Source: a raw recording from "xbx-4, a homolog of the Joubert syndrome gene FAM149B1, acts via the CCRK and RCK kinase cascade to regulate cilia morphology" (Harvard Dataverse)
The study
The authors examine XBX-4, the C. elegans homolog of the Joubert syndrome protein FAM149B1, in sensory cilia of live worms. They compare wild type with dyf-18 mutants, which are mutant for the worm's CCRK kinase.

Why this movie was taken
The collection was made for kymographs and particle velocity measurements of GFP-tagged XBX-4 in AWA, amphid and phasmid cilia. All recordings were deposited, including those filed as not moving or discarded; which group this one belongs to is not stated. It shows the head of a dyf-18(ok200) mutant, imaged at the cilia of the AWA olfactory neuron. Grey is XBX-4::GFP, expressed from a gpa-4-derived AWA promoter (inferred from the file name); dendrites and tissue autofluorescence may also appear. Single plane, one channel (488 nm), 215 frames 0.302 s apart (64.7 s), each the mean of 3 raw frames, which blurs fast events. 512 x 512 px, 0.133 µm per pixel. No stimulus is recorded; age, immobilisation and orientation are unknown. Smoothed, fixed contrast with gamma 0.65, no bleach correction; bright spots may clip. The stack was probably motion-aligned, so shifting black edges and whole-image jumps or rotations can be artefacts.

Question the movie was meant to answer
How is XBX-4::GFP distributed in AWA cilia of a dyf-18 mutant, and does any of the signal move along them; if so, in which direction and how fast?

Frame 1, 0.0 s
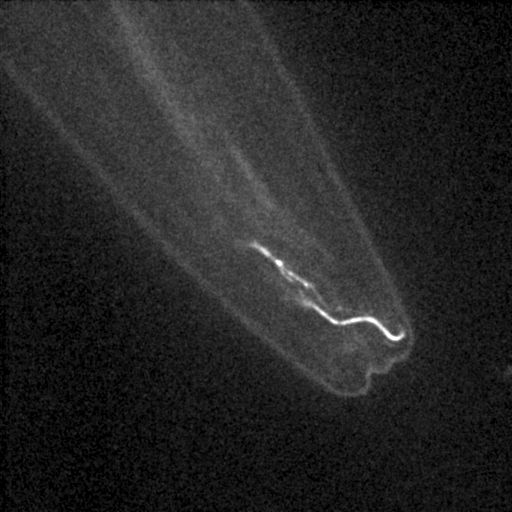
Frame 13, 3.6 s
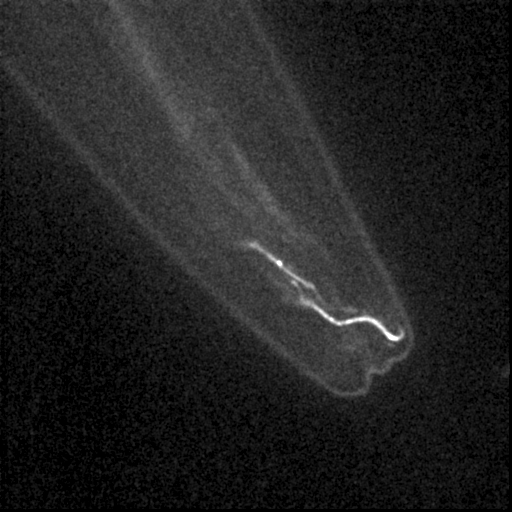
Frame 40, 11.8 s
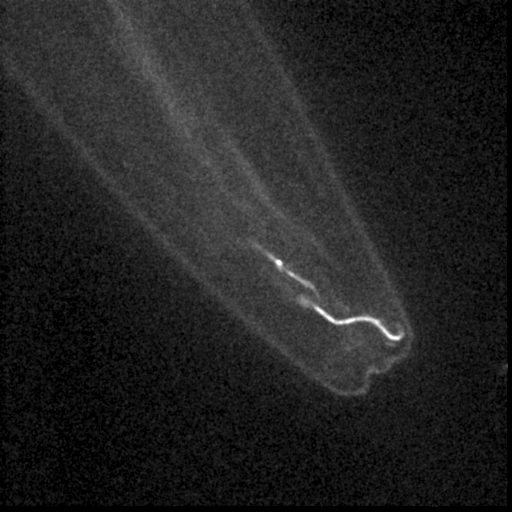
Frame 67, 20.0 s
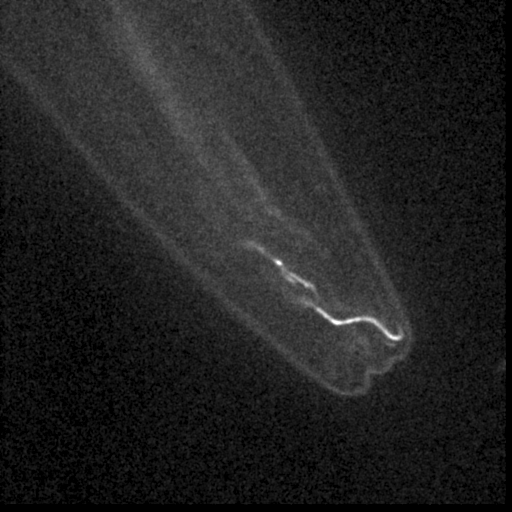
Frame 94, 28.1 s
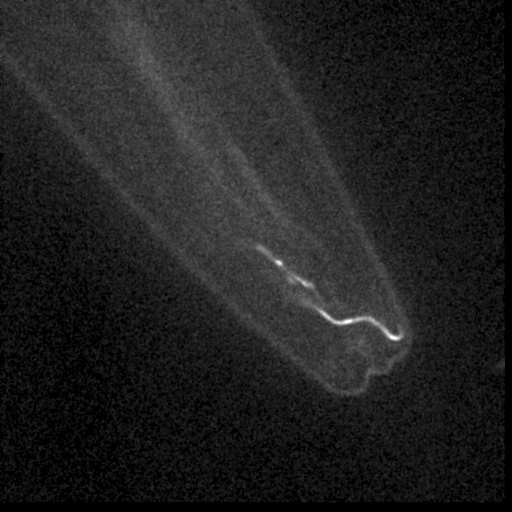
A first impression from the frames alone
XBX-4 is still carried as repeated directed trains in a cilium lacking DYF-18/CCRK. Frames and notes: discrete XBX-4 pools leave the patch repeatedly and move steadily toward the hook (about 0.70 to 0.75 µm/s) and backward along the side process (about 0.6 µm/s), for example 32.3 to 42.1 s. Inference: the patch is the ciliary base and these are anterograde IFT-like runs, so DYF-18 is not strictly needed to load or move XBX-4. This separates a cargo-loading role for the kinase from its known roles in cilium length and branching. Load, frequency and speed could still be altered, and no wild type is available here.

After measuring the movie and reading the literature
A cilium protein still travels without its partner kinase
In one worm lacking the kinase DYF-18, packets of the cilium protein XBX-4 repeatedly left one patch of a smell neuron's ending and ran outward along two strands at speeds typical of motor-driven transport, a kind of measurement the movie's authors had already deposited.

Tests that would fix the mechanism could not be run: there is no IFT or base marker, no motor mutant and no usable wild type. What follows is directed motion, seen; its cause is inferred.

AWA is an olfactory neuron whose cilium is normally a branched tree. In this dyf-18 mutant, lacking the CCRK kinase, XBX-4::GFP marks long strands and a backward side process. Kymographs show repeated, parallel, sloped tracks. Trains run toward the nose-tip hook at 0.75 µm/s, and from a diffuse patch backward along the side process at 0.60 µm/s, crossing a bright stationary node and continuing at about 0.65. Outward power exceeds reverse 8 to 17 fold. Six to eight events were counted on each measured segment, and the 32-42 s example is real. The first reader's observation is confirmed. Frame averaging, alignment and bleaching cannot make such slopes, but a single plane can superimpose two cells, so the common patch may be apparent only.

Some measurements are weaker. End-to-end correlation on the anterior strand is 0.25, and faint fast reverse scores slightly exceed the null until common flicker is removed. Release from the patch is less well resolved than the runs.

The speeds lie in the published kinesin-II to kinesin-II-plus-OSM-3 range (0.55-0.79 µm/s), so anterograde IFT is the best explanation (about 80%). That DYF-18 is not strictly needed for XBX-4 to move is fair for this animal. That this separates a cargo-loading role from the kinase's other roles is not supported: loading and frequency could not be compared with wild type, and because XBX-4 is placed upstream of DYF-18, its movement without the kinase is expected.

The pattern and speeds appear in 1 of 4 dyf-18 movies. A second, 024, has clear trains but at 1.25 µm/s on one posterior strand, with ambiguous neighbours; 033 and 044 give only weak scores. Clear tracks appear in 0 of 2 wild-type movies, where weak scores are common and detection was imperfect. No genotype difference is claimed; the record warns that some recordings were filed as not moving or discarded.

An upper strand missed by the first reader moves at 1.36 µm/s near the node. With 024 this hints at fast and slow strands, OSM-3-like or dynein-like. It is a lead only.

The authors deposited kymographs and velocities of XBX-4::GFP in AWA of wild type and dyf-18, so the central finding is the measurement the study made. The paper's text could not be opened. Interest is low: real, but ordinary and already the authors' own.

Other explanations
1) Retrograde (dynein) transport: under 10% for the two strands claimed (slower than the 1.1-1.35 reported; divergence from one patch). About 35% for the fast upper strand, whose speed fits dynein and OSM-3 alone (1.2-1.3) equally.
2) Dendritic vesicles or non-ciliary branches: about 15% for the side process. Branches at the AWA cilium base in IFT mutants lack kinesin-2 motors but contain microtubules (PMC11593760); untested here.
3) In-place brightening, focus, bleaching, alignment or processing: under 1% for the main tracks. Whole-image effects act on all positions together and cannot give 0.6-0.75 µm/s slopes while the node stays within 3 px. Averaging 3 raw frames blurs a train by about 0.2 µm and baseline normalisation adds dark flanks; neither makes slopes, and tracks are visible in the unnormalised kymographs.
4) Left and right AWA overlapping in depth: about 25%. A single optical plane can superimpose strands of different cells, so strand connections, and the common patch, may be apparent only; the motion remains.

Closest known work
Nearest by content: PMC8692433 (source; tried, could not be opened): same protein, mutant and cell; by its record, velocities measured.
Nearest opened: PMC9391949, same lab: DYF-18 acts upstream of DYF-5 in AWA, XBX-4 regulates DYF-18, kinase loss elongates cilia. Same pathway, cell and allele; morphology only, no XBX-4 movement.
PMC3112216 (opened in part): IFT speeds 0.55 (kinesin-II alone), 0.75-0.79 (both motors), 1.2-1.3 (OSM-3), retrograde 1.1-1.35 µm/s. Same speeds; different cargo, genotypes and cilia.
PMC11593760 (opened in part): OSM-6 IFT in the AWA stalk, citing Maurya 2019; base branches when IFT is lost; no dyf-18 XBX-4.
PMC3555793 (opened): IFT continues after RCK-kinase knockdown in mammalian cells, faster after MOK loss; different kinase and organism.
PMC11217292 (opened in part): DYF-5 loss restores cilia with hyperactive OSM-3; no XBX-4.
Not read: Maurya et al. 2019 Curr Biol (a wrong id, PMC6550325, was tried; a check gives PMC6482063), which may hold IFT velocities in dyf-18 AWA.
Left as possibly new: only the different speeds on different strands, and that is unchecked against the source paper.

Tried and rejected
Wild-type comparison: 0 of 2 with clear tracks, poor planes, weak scattered scores in 7 of 10 segments; no claim made. First velocity scan on long paths returned undefined scores and was redone in 5 µm segments with common-mode removal. Linking anterior-strand trains to the upper strand at a shared branch: weak correlations (0.17-0.29) with implausible negative lags, not supported; continuity along the upper strand is also weak (r 0.28 across the middle). Weak scores in 033, 044 and the rest of 024 not counted. Ten searches found no readable paper reporting XBX-4 movement in dyf-18.

